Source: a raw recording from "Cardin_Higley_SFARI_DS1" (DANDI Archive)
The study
MeCP2 regulates gene expression; its loss causes Rett syndrome and its excess causes MECP2 duplication syndrome. The authors imaged the neocortex of awake, head-fixed mice to compare large-scale activity in control, MeCP2 knock-down and MeCP2 overexpression animals.

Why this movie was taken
It is one excerpt of many recordings, not chosen for its content. Male mouse 102, CRISPR MeCP2 knock-down. Dorsal neocortex, both hemispheres from above; widefield GCaMP (470 nm excitation) brightens with pooled activity of many cells per pixel; blood-flow effects were corrected by the authors. Left: fluorescence, fixed contrast, gamma 0.7. Right: dF/F against each pixel's clip mean, -2.6% (black) to +4.1% (white), smoothed, dim and noisy pixels damped. Midline and rear-vein changes are likely residual blood signal; mottling is noise. 200 frames, 0-59.7 s, about 0.3 s apart, each averaging 3 raw frames (10 Hz); every 4th line used, then interpolated. No motion or bleaching correction by the movie makers; scale not recorded; view may be rotated or mirrored. No stimulus listed. Mean wheel speed per 2 s is 0 cm/s until the last bin (1 cm/s); face movement is 7-29 on a 0-100 session scale.

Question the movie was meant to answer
How does cortical fluorescence vary over space and time in this awake knock-down mouse, and does it relate to the recorded movement?

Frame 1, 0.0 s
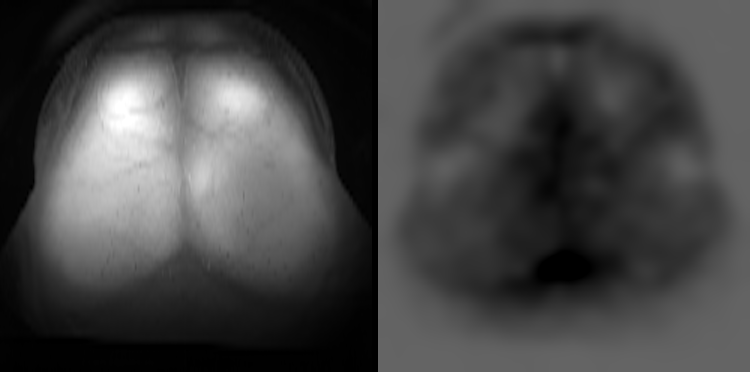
The two cortical hemispheres lie on either side of the midline, with the frontal end probably toward the olfactory bulbs at the narrow end of the view and visual cortex toward the wide rear. In these sheets of neurons, local recurrent circuits, callosal axons and thalamic input synchronise firing across areas, and arousal-linked neuromodulators set the overall tone. Spikes and synaptic input let calcium into cells; GCaMP binds it and brightens, so each pixel pools many cell bodies and much neuropil, lagging spikes by a fraction of a second. MeCP2 binds methylated DNA and tunes neuronal gene expression; in other work its loss disturbs the balance of excitation and inhibition. The recording asks how this knock-down cortex fluctuates on its own and whether those fluctuations follow movement. Without a control alongside, it cannot isolate the knock-down's effect.

The mouse is awake with its wheel still, and its cortex starts in a low-activity phase: most of both hemispheres sits below its own clip mean, lowest medially, while a lateral patch on each side, possibly somatosensory, stays nearer the mean. That rough symmetry suggests shared bilateral drive. The strongest dip, at the rear midline, probably reflects blood in the venous sinuses. Brighter frontal baseline fluorescence may reflect GCaMP expression or illumination, not greater firing.

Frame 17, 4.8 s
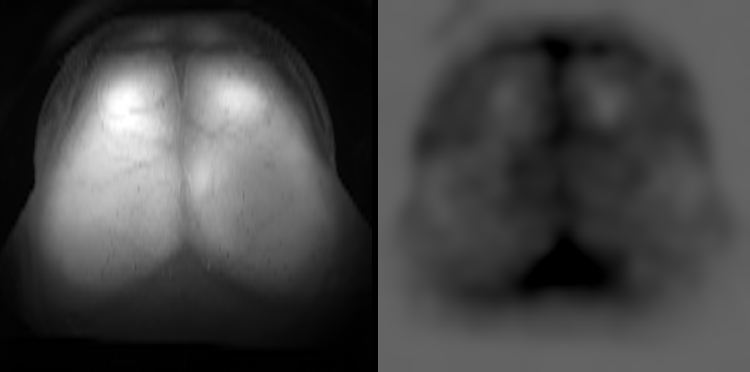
The cortex does not leave its low phase cleanly. Both hemispheres rise together only for a moment, reaching about their clip mean at 0.9 s and slightly above it toward the rear while anterolateral cortex stays below, then fall back to about 1% below it by 1.8 s. A partial recovery at 2.4-3.0 s gives way to a second deep low at 4.8 s. Such bilateral swings with a still wheel fit spontaneous changes in shared drive, probably from callosal and thalamic synchrony or arousal-linked neuromodulators; locomotion is not needed, though small face movements could contribute.

The return to low activity is uneven. From about 3.3 s paired medial frontal patches, possibly secondary motor cortex, hold up better than the cortex behind them and stand slightly above their mean at 4.2 s. By 4.8 s they too are below it, though less so than the cortex around them. This suggests that local recurrent and callosal firing there is sustained for a little longer while other areas quieten.

The rear midline, which had partly recovered, darkens again after 3.3 s and spreads into a wedge, probably more blood in the venous sinuses. Because it was also dark during the first low, residual blood signal may deepen the cortical dips.

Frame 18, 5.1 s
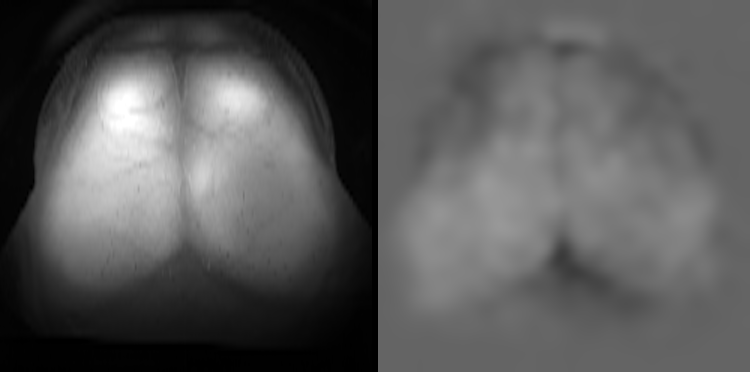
The cortex leaves its second low almost at once: both hemispheres climb together within one 0.3 s step, from more than 1% below their clip mean to slightly above it. GCaMP can rise this fast when many neurons fire together, so a shared burst of thalamic, callosal or arousal-linked drive could explain it, with the wheel still.

The gain is greatest in medial parietal cortex (about 2.5%) and strong in posterior-lateral cortex, probably including somatosensory, retrosplenial and visual areas. Anterolateral cortex gains less and stays slightly below its mean. The medial frontal patches also rise, by only about 1%, so they no longer stand out. The balance therefore shifts from frontal to posterior cortex.

The rear-midline wedge fades in the same step, as does the dark frontal midline. A change in sinus blood volume would usually be expected to be slower, so my earlier attribution of the wedge to more venous blood looks less secure. The brain does not shift measurably in the plane of view, however, so a sudden pressure change or imperfect blood correction is the likelier alternative, and could exaggerate the cortical jump too.

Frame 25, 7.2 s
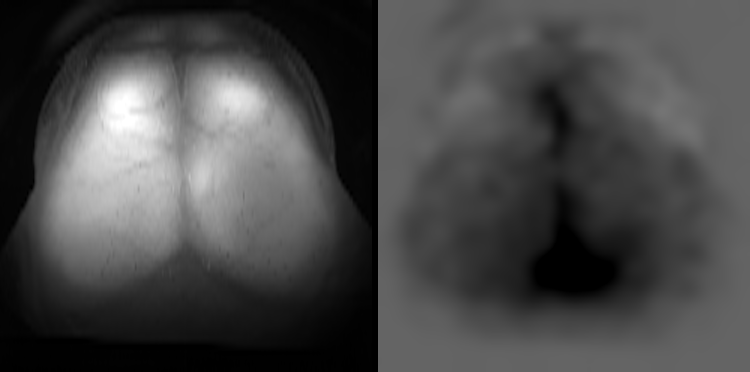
The cortex loses its posterior activity surge within about a second, and front and rear then swap roles. Frontal areas fall first, while posterior cortex stays near or above its mean until about 5.7 s, for longer in one hemisphere; by 6.0 s both hemispheres are low. Shared drive probably wanes here, with the lingering side held up by local recurrent firing.

From 6.6 to 7.2 s, paired anterolateral areas, possibly motor and somatosensory cortex, climb from among the lowest signals to slightly above their mean, while posterior and medial cortex sinks further. A purely uniform arousal signal would not produce opposite changes, so region-specific thalamic or corticocortical input is likely. Small facial movements could contribute, but the wheel is still.

The rear-midline dip shrinks by 6.6 s, then expands and extends along the midline, as expected over the sagittal sinus and its confluence. That strengthens a vascular contribution, as does the lack of any measurable shift of the brain in the plane of view; the neighbouring posterior dip may therefore overstate neuronal quieting.

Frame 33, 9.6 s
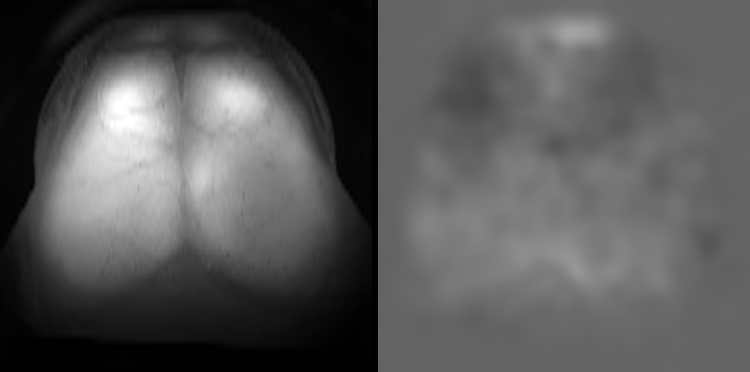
The cortex passes through its deepest low so far, then rebounds from the rear, repeating the pattern of 5.1 s. The paired anterolateral areas, possibly motor and somatosensory, keep building until 7.8 s, about 1% above their mean, while posterior cortex stays well below its own. They then drop to about 1.6% below within one 0.3 s step and join a bilateral low that lasts, with slight relief at 8.4 s, until 8.7 s. Their brief activity therefore looks like a regional event riding on waning shared drive.

Between 8.7 and 9.3 s both hemispheres climb steeply, and by 9.6 s posterior cortex is slightly above its mean while anterolateral cortex remains at or below it. This recurrence suggests that renewed thalamic or arousal-linked drive favours posterior networks, with the wheel still.

The rear confluence stays dark throughout, even while the anterolateral areas are active, and recovers last, between 9.3 and 9.6 s. The far-frontal midline, possibly bordering the olfactory bulbs, also ends above its mean. Blood volume and cortex therefore share part of their time course, perhaps through arousal-linked blood flow, but residual blood signal probably inflates the swing's size near the midline.

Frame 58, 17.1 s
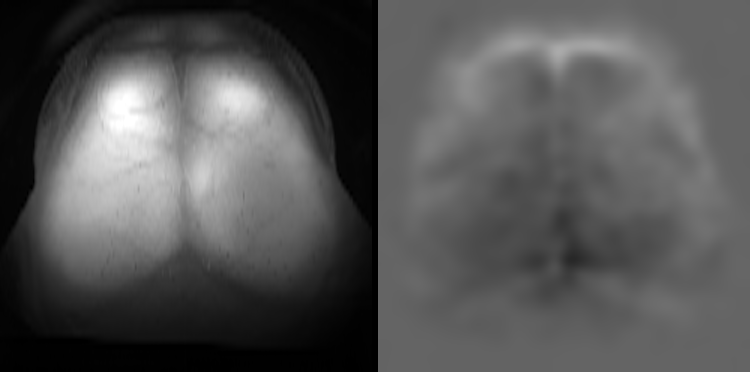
The frontal cortex produces by far the strongest event so far. After a bilateral low at 14.1 s, neurons in mirrored anterolateral frontal patches become strongly active together within one 0.3 s step at 14.7 s, driving GCaMP beyond the top of the display range (+4.1%). Activity extends more weakly along the lateral margins, while posterior cortex stays near its mean. The frontal signal more than halves by 15.0 s; medial and posterior cortex then rises, to about 1.4% medially at 15.3-15.6 s, and the patches sink more than 1% below their mean by 16.2-16.5 s. This is therefore a brief frontal burst followed by a rearward shift, with calcium clearing soon after firing drops.

These patches probably include anterolateral and secondary motor cortex. In other mouse studies, anterolateral motor cortex sustains activity through a thalamic loop and is needed for licking (PMC8285666). A small orofacial action is plausible despite the still wheel, but mean face movement in this 2 s bin is ordinary for the clip (20 on a range of 7-29). Callosal or shared thalamic input could synchronise the two sides.

Before the burst, a widespread bilateral rise of about 1.2% at 11.1 s, strongest frontally, gives way to a posterior-weighted one at 12.3-12.6 s; by 17.1 s medial-posterior cortex has quietened. The rear midline is already dark before the burst, so its signal does not follow frontal cortex. The bright frontal rim of 16.5-17.1 s may be residual blood signal.

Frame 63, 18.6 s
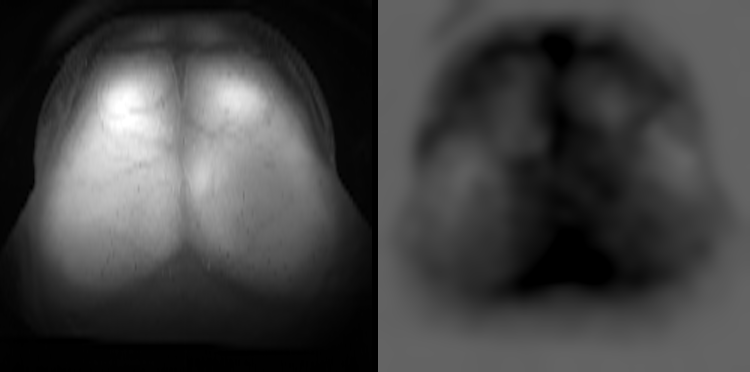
The cortex slides into another bilateral low, but over about 1.5 s rather than in one step, and areas quieten in sequence. Posterior and medial cortex falls first, while anterolateral cortex is still slightly above its mean at 17.4 s. By 18.0 s the anterolateral margins have dropped too, so shared thalamic or arousal-linked drive is probably waning, with local circuits setting when each area lets go.

Lateral patches, possibly somatosensory cortex, then recover to near their mean, in one hemisphere by 18.3 s and clearly in both by 18.6 s, while medial cortex keeps sinking. This resembles the opening low and suggests that sensory thalamic or local recurrent input can sustain these areas; whisker or face movement might supply it, though the wheel is still.

The rear-midline wedge widens steadily as the frontal midline and rim turn from bright to strongly dark. That gradual spread along probable sinuses fits rising venous blood better than abrupt brain movement, so the medial cortical dip is probably exaggerated.

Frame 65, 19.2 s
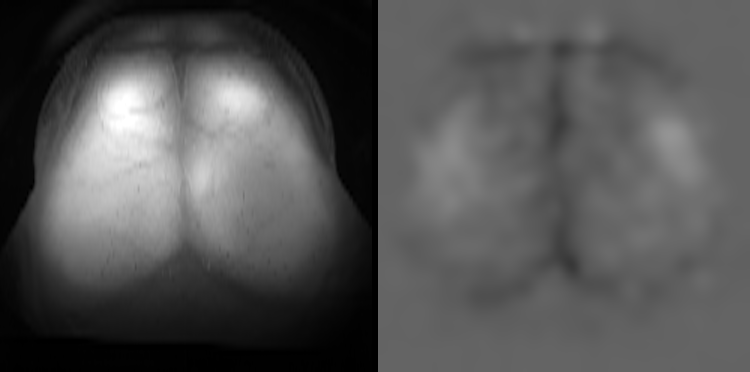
The cortex leaves this low abruptly: both hemispheres rise about two-thirds of the way to their clip mean in a single 0.3 s step by 18.9 s, then reach about the mean by 19.2 s. A synchronous return of thalamic or arousal-linked drive could do this. Unlike the rebounds at 5.1 and 9.6 s, this one does not favour posterior cortex. The paired lateral patches, possibly somatosensory cortex, were already the least suppressed areas and now stand modestly above their mean. Because they keep their lead through the larger shared shift, local recurrent or sensory thalamic activity probably persists there.

The rear-midline wedge largely vanishes in the first step, but the frontal midline stays strongly dark until the second, leaving a thin dip along the probable sagittal sinus. The brain does not shift measurably in the plane of view, so movement is an unlikely cause. The slow build-up fits venous filling, and the fast release suggests a sudden pressure change or imperfect blood correction. Part of the cortical jump may not be neuronal.

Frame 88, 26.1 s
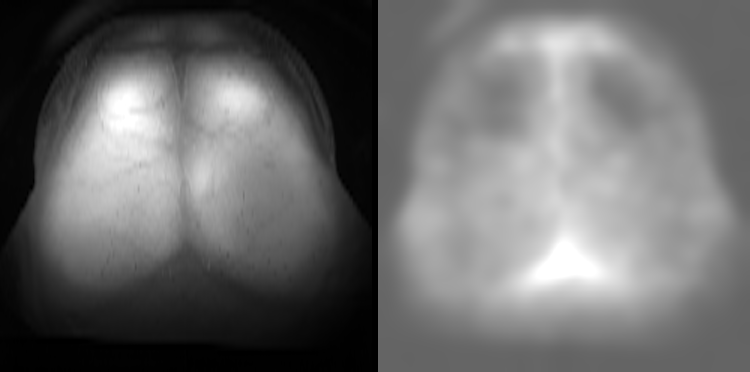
The frontal cortex re-engages twice in this stretch, and the cortex ends it with its most widespread rise so far, though much of that rise may not be neuronal. After a mild bilateral low at 20.4 s, mirrored anterolateral frontal patches build from 21.9 s to about 2% at 22.2 s and fade by 23.1 s, slightly later in one hemisphere, while posterior cortex stays near its mean. A second low by 24.0 s is broken at 24.3 s by frontal and lateral areas rising 1.3-1.8% together, and 0.3 s later medial parietal cortex leads instead. Frontal motor networks therefore fire in brief, repeated events, each weaker than the 14.7 s burst, and some pass activity rearward or share drive with the rear in sequence.

By 26.1 s nearly all cortex is well above its mean, about 2.4% in medial parietal cortex, yet paired frontal patches, possibly secondary motor cortex, reach only about 0.6%. An arousal-linked surge that largely spares frontal circuits could explain this. However, the signal is strongest over the probable venous confluence, follows the midline and spreads beyond the cortical border, so reduced blood absorption probably contributes heavily. At 19.8-20.4 s the confluence brightened while cortex was only briefly raised and then low, so vascular and cortical signals need not move together. The wheel remains still, so locomotion does not explain the rise.

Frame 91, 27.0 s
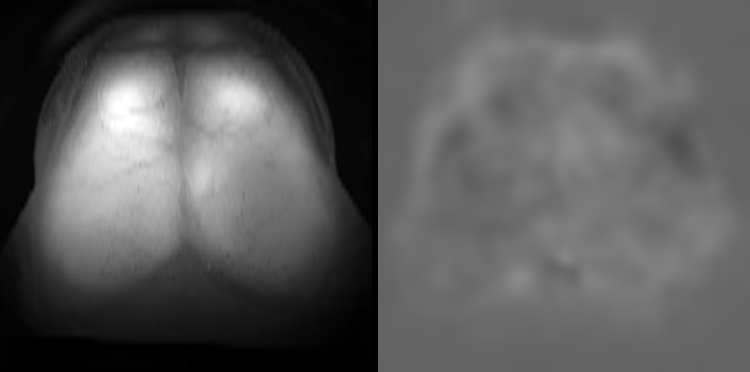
The cortex loses its widespread rise in under a second and settles near its clip mean, so this was a brief transient rather than a lasting shift to an aroused state. The largest drop, within 0.3 s, is shared by both hemispheres and the probable venous confluence, whose wedge shrinks to a spot and is nearly gone by 27.0 s; the midline signal outlasts much of the cortical rise, clearing after 26.7 s. Falling synchronous firing and GCaMP's calcium unbinding could contribute, but this shared collapse supports a large blood component.

The paired frontal patches, possibly secondary motor cortex, change much less and dip slightly below their mean at 26.7 s before recovering. Frontal neurons may therefore have been quieter during the rise than they appeared, with a shared non-neuronal signal masking it. By 27.0 s, small mirrored anterolateral areas, possibly somatosensory or motor, are weakly below their mean, perhaps through reduced thalamic or callosal drive. The wheel remains still.

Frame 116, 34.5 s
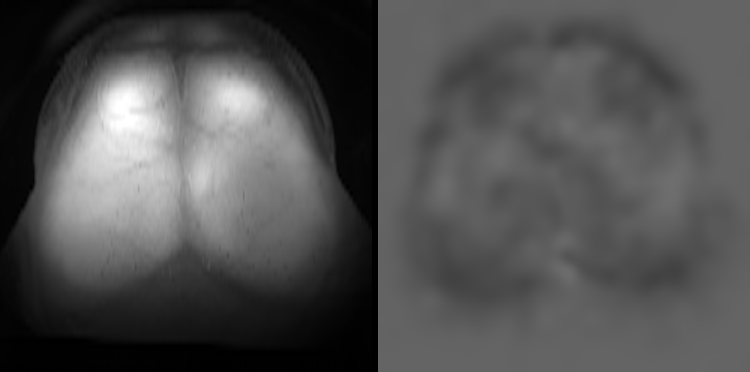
The frontal cortex fires another strong burst, at 31.2 s, after the cortex alternates between front and rear. At 27.6-28.2 s posterior cortex is low in both hemispheres while anterolateral frontal cortex is up to 1% above its mean; by 29.4-29.7 s this reverses, with paired central areas, possibly somatosensory or parietal, about 1% above theirs. Competing thalamic or corticocortical drive could produce such see-saws, with the wheel still.

The mirrored anterolateral frontal patches, probably motor cortex, jump within 0.3 s to about 2.5% at 31.2 s, peaking above 3%, while medial parietal cortex falls more than 1% below its mean. They lose most of this by 31.5 s. Face movement in this 2 s bin is the lowest of the clip (7), which argues against a large orofacial action and suggests that these circuits can fire together without overt movement.

By 32.1 s mirrored lateral areas, probably sensory cortex, have fallen well below their mean while frontal cortex is back at its own. Reduced thalamic input or stronger local inhibition, synchronised across hemispheres, might explain it. If these overlap the lateral patches that resisted earlier lows, such resistance is not fixed. The venous confluence darkens before and during the burst, so the adjoining posterior dip is uncertain, but the separate lateral pair is harder to attribute to it. Anterolateral cortex dips again at 33.6-33.9 s, and by 34.5 s most cortex sits slightly below its mean.

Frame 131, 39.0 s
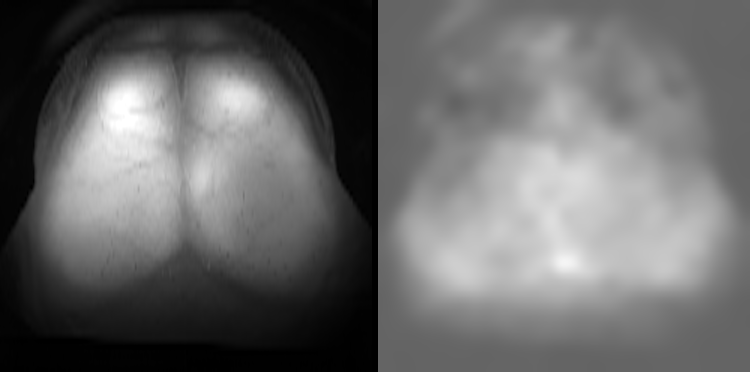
The posterior cortex surges in both hemispheres within one 0.3 s step: still at or slightly below their mean at 38.7 s, parietal, retrosplenial and probably visual areas stand 2.3-2.9% above it by 39.0 s, while paired frontal patches, possibly secondary motor cortex, reach only about 0.5%. This repeats the pattern at 26.1 s with a clearer front-to-rear divide, so synchronous thalamic or arousal-linked drive to posterior networks becomes more plausible. The signal still peaks at the probable venous confluence and spills past the rear cortical border, so blood probably inflates it. However, the confluence was already bright at 38.1-38.7 s while cortex was near its mean, so its signal alone does not set the cortical level.

Before this, anterolateral frontal cortex in one hemisphere briefly lags at 35.4 s, and at 35.7 s a bilateral rise of about 1% peaks in medial parietal cortex and is stronger in the other hemisphere posteriorly. At 36.9-37.2 s paired anterolateral frontal cortex, probably motor, rises to about 1.7%, with the midline and rim also bright, so frontal firing and residual blood signal are probably mixed there. The wheel is still, so locomotion does not explain the surge.

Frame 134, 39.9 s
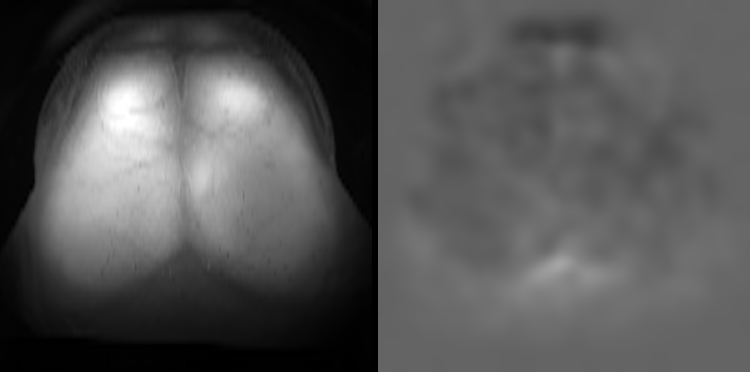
The cortex ends its posterior surge within 0.9 s, medial areas leading and posterior-lateral areas holding on longest. At 39.3 s the medial parietal and probable retrosplenial signal has dropped sharply, while mirrored posterior-lateral cortex, probably visual, stays well above its mean. By 39.6 s only a weak posterior-lateral excess remains, and by 39.9 s most of both hemispheres sits slightly below its mean. Waning shared drive, with local recurrent or visual thalamic input briefly sustaining firing, could give this order; GCaMP's own decay may also prolong it.

The probable venous confluence loses its peak by 39.3 s, before the posterior-lateral signal does. Unlike the shared collapse after 26.1 s, this supports a neuronal component in those lateral areas, though the medial part remains uncertain. At 39.9 s a thin bright rim follows the rear cortical border while the frontal rim darkens. The brain does not shift measurably in the plane of view, so these edge changes more likely reflect blood in the sinuses at the two ends. The wheel is still.

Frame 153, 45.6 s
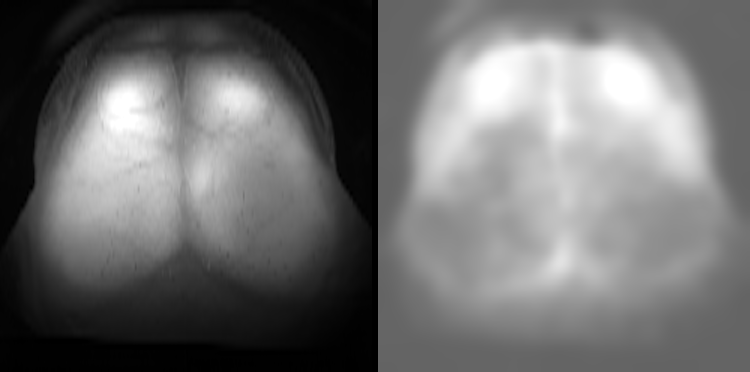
The frontal cortex re-engages three times, with a deep suppression before the last and largest event. Mirrored anterolateral patches, probably anterolateral and secondary motor cortex, rise to about 1.8% at 40.5 s and again at 41.4-41.7 s, to about 2.2%, while posterior cortex stays near its mean. By 42.6 s anterolateral cortex has swung about 2% below its mean, most strongly along its lateral margins, before recovering by 43.8 s. A weaker undershoot followed the 14.7 s burst but none follows the 40.5 s event, so recruited inhibition or lost thalamic drive may follow some frontal bursts; delayed, imperfectly corrected blood inflow could also contribute.

After a slight bilateral low at 44.4-45.0 s, the patches surge within 0.6 s past the display range by 45.6 s, with strong activity along the lateral margins. Unlike at 14.7 s, posterior cortex also rises, by about 1% laterally and 2.4% in medial parietal cortex, suggesting arousal-linked drive added to a frontal motor event. The wheel is still and mean face movement in this 2 s bin is ordinary for the clip (22), so any orofacial action was small or brief. The probable venous confluence is bright here but was dark at 14.7 s, so the frontal pattern does not depend on its signal. The bright midline and rim suggest that blood adds to the widespread part.

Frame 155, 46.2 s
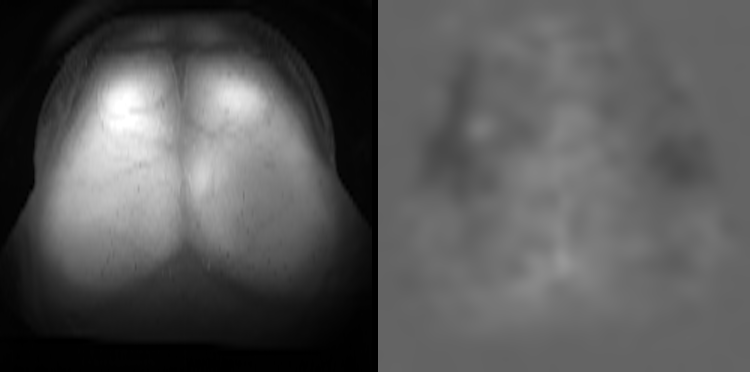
The cortex ends its frontal burst in about 0.6 s, and the activity balance shifts rearward as the surge fades. By 45.9 s the mirrored frontal patches have dropped from the top of the display range to about half that level, near 1.9%, while medial parietal and probable retrosplenial cortex has risen very slightly, to about 2.5%. Such opposite changes suggest that frontal firing falls steeply while corticocortical or arousal-linked drive briefly persists in posterior networks, although midline blood signal may add to the medial rise. So steep a fall needs fast calcium unbinding from GCaMP, or a non-neuronal part in the peak.

By 46.2 s most cortex is near its mean, with a weak medial-posterior excess. Mirrored lateral areas, possibly somatosensory, are slightly below theirs, but the frontal patches are not. This is a mild version of the lateral undershoot at 42.6 s, again consistent with recruited inhibition, reduced thalamic drive or delayed blood inflow. The wheel is still, so locomotion does not explain this brief event.

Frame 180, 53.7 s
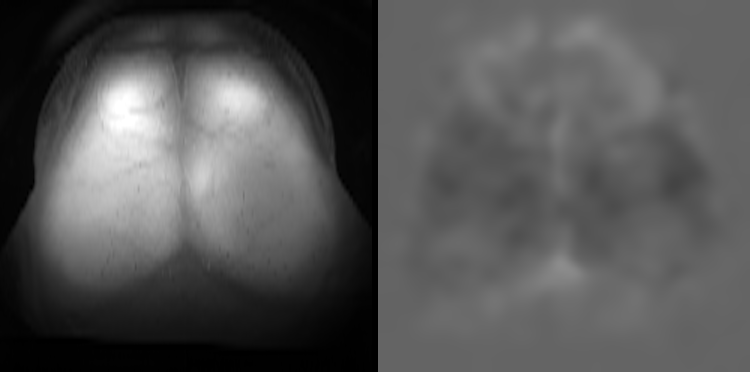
The frontal cortex keeps firing brief events after the large burst, on an otherwise modestly swinging cortex. Mirrored frontal patches rise to about 1.2% at 46.8 s and fade by 47.7 s. At 48.0 s anterolateral cortex and its lateral margins fall about 1% below their mean in both hemispheres; after a momentary frontal recovery at 48.3 s a weaker dip at 48.6 s is deeper in one hemisphere, so local circuits shape these lows as well as shared drive. Recruited inhibition, lost thalamic drive or delayed blood inflow could follow frontal activity, but such lows also occur without it, so the link is weak.

By 51.3 s medial and frontal cortex is low while lateral patches, possibly somatosensory, stay near their mean; at 51.6 s posterior cortex is briefly slightly above its mean, and by 52.5 s a mild low has returned, deepest anterolaterally.

At 53.4 s the frontal cortex fires again: mirrored frontal patches and the lateral margins jump to about 2%, with a smaller rise in posterior-lateral cortex, in one 0.3 s step. By 53.7 s only a frontal-anterolateral crescent remains slightly above its mean, while central and lateral cortex is low. Thalamic or callosal drive to motor cortex could synchronise the two sides. Mean face movement in this 2 s bin is low (12) and the wheel is still, so overt movement is not required. The probable venous confluence is bright during the last lows and the burst, so they do not simply share its signal.

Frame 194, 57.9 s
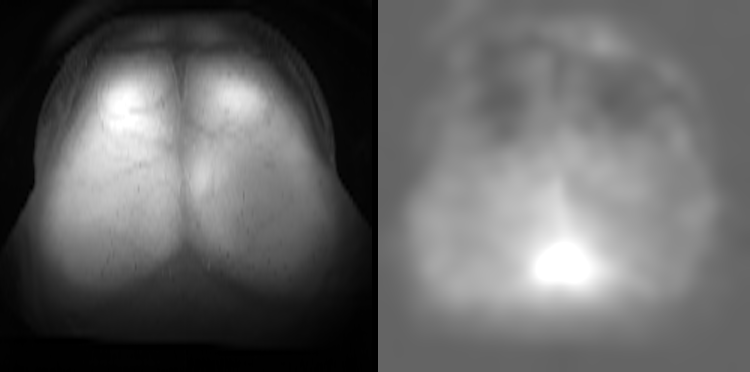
The posterior cortex surges twice more. A bilateral low at 54.0 s reverses within 0.3 s, and by 54.6 s posterior cortex stands 1.2-1.7% above its mean while frontal patches stay slightly below theirs. A weaker front-to-rear gradient persists, with the frontal patches low, and at 57.9 s the rear two-thirds of both hemispheres rises again, to about 2% in medial parietal cortex, while paired frontal patches, possibly secondary motor cortex, only recover to their mean. Thalamic or arousal-linked drive favouring posterior networks, with frontal circuits inhibited or deprived of input, could explain this opposition.

The probable venous confluence brightens strongly by 55.5 s, fades at 57.0 s, then exceeds the display range at 57.9 s and spills past the cortical border, so reduced blood absorption probably inflates the medial-posterior part of the later surge. At 54.6 s the confluence is no brighter than neighbouring cortex, so that surge is easier to read as neuronal. Thin dark strips along both anterolateral borders at 57.3-57.6 s vanish by 57.9 s; the brain does not shift measurably in the plane of view, so blood near the edge is a likelier cause than movement.

The wheel first registers motion in the next 2 s bin, so the later surge may accompany preparation to move; similar surges without locomotion weaken that link.

